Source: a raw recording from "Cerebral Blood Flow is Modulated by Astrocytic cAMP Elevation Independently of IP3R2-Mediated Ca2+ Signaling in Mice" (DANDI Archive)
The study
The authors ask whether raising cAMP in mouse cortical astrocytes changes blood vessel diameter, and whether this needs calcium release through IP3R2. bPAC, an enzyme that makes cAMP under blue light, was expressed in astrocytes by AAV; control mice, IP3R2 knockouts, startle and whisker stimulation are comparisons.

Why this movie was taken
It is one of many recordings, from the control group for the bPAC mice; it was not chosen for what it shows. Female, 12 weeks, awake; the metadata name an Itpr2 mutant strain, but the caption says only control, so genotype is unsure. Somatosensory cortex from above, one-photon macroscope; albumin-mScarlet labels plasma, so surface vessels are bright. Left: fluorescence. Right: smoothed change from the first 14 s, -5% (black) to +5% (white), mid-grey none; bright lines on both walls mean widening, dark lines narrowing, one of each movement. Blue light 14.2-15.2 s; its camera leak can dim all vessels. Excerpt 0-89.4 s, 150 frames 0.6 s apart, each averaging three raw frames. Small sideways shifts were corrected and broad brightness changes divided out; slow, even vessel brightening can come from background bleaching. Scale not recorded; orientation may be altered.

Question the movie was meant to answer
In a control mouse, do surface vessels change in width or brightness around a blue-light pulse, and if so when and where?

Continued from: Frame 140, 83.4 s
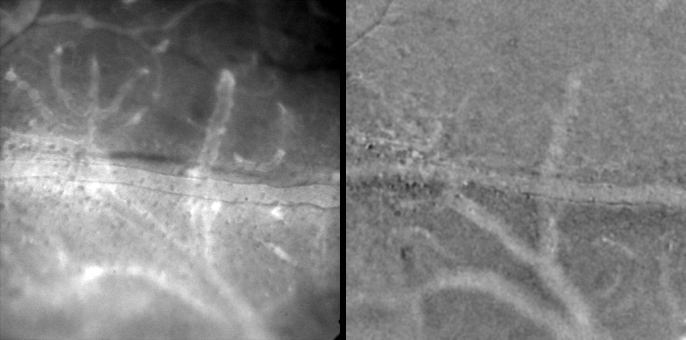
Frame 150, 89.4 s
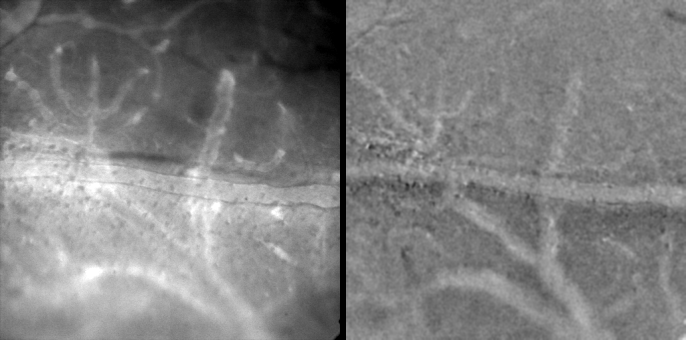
The vessel tree ends the recording still cycling, while the fine winding vessel probably carries a passing patch of plasma-rich blood. The oblique tributary dips at 84.0 s, recovers by 85.8 s, narrows to a thin bright strand at 86.4 s, brightens by 87.6 s, dips at 88.2 s and rises again by 89.4 s, now with the fan. The trunk and lower crossing vessel peak with the tree at 85.8 and 87.6 s. The band is near its strongest through 85.2-86.4 s, at first with the trunk, but stays bright as the tree dips at 86.4 s and falls as the tree rises at 87.6 s, so they do not share one brightness or focus change.

In the winding vessel, signal rises along the arch at 87.6 s, concentrates further along toward the lower arc at 88.2 s, and is nearly gone by 89.4 s. This repeats the moving stretch at 45.0-45.6 s and fits moving plasma.

The tree's lows now stay above rest, from altered blood content or volume, or from bleaching. No paired wall lines establish widening, and swings before and long after the pulse leave no clear light-locked response in this control.

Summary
Albumin-mScarlet shows plasma in cortical surface vessels. The oblique tributary and band-crossing vessel join a common trunk, near the lower arc; this convergence suggests veins, but flow direction was not seen. The tributary, trunk and arc are darker inside than along a margin, so their blood probably also absorbs light. Brightening may mean more plasma, fewer red cells or less blood.

The tree was never still. It swung by about 0.5-1% roughly every 3.6 s, before and after the light: dips at 0 and 11.4 s, a rise at 13.2 s, near its mean at 15.0 s, bright at 16.2-16.8 s and back at rest by 18.0 s. Later peaks came near 24.0, 36.0, 44.4, 52.8, 56.4, 61.2, 66.0, 74.4 and 81.6 s. The tree and band also drifted up by about 0.5-1% across the recording. Vessels in three other control recordings drifted similarly, so background bleaching may contribute. Small brain shifts followed the same cycle, so movement, arousal or vasomotion may drive it; none was measured independently.

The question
This movie answers the question partly. Vessel brightness changed: the tributary, crossing vessel and trunk brightened at 15.6-16.8 s, and the gain was gone by 18.0 s. The trunk's rise matched its pre-pulse rise at 11.4-13.2 s; the upper crossing vessel's was slightly larger than any before the light. Larger levels came long afterward, so one pulse cannot separate a brief light or startle response from coincidence. No sustained light-locked change appeared. No paired wall lines appeared, although the same display shows them near the pulse in two other control recordings, one from this mouse. Widening of that size was therefore not seen in large vessels here; smaller diameter changes, or dilation of thin vessels, remain possible. Uncertain genotype prevents any conclusion about IP3R2.

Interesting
The distant arcade and a thin vessel beyond the band brightened about 0.6-1.2 s before the tree and were low at its peaks (23.4, 37.8, 43.8, 65.4, 73.8 s). In awake mice, vasomotion at 0.05-0.25 Hz passes from arteries to veins with a delay of about 0.3 s (PMC12361817), so the arcade may be arterial. I am confident of the order, less of the cause; faster imaging of diameter and flow direction would test it.

The band gains signal between its edges and sometimes opposes the tree or fan (darkest at 43.2 s, weak at 49.2 and 83.4 s), while the fan's stem and tributary seem to pass beneath it. It could be a dural vessel. Confidence is moderate to low; depth-resolved imaging with movement records would help.

Bright stretches shift along the winding vessel at 45.0-45.6, 51.0-52.2 and 87.6-88.8 s, each starting at the arch. They may be plasma-rich packets, though successive filling could imitate this. Confidence is moderate; two-photon line scans of red-cell passage would distinguish these.

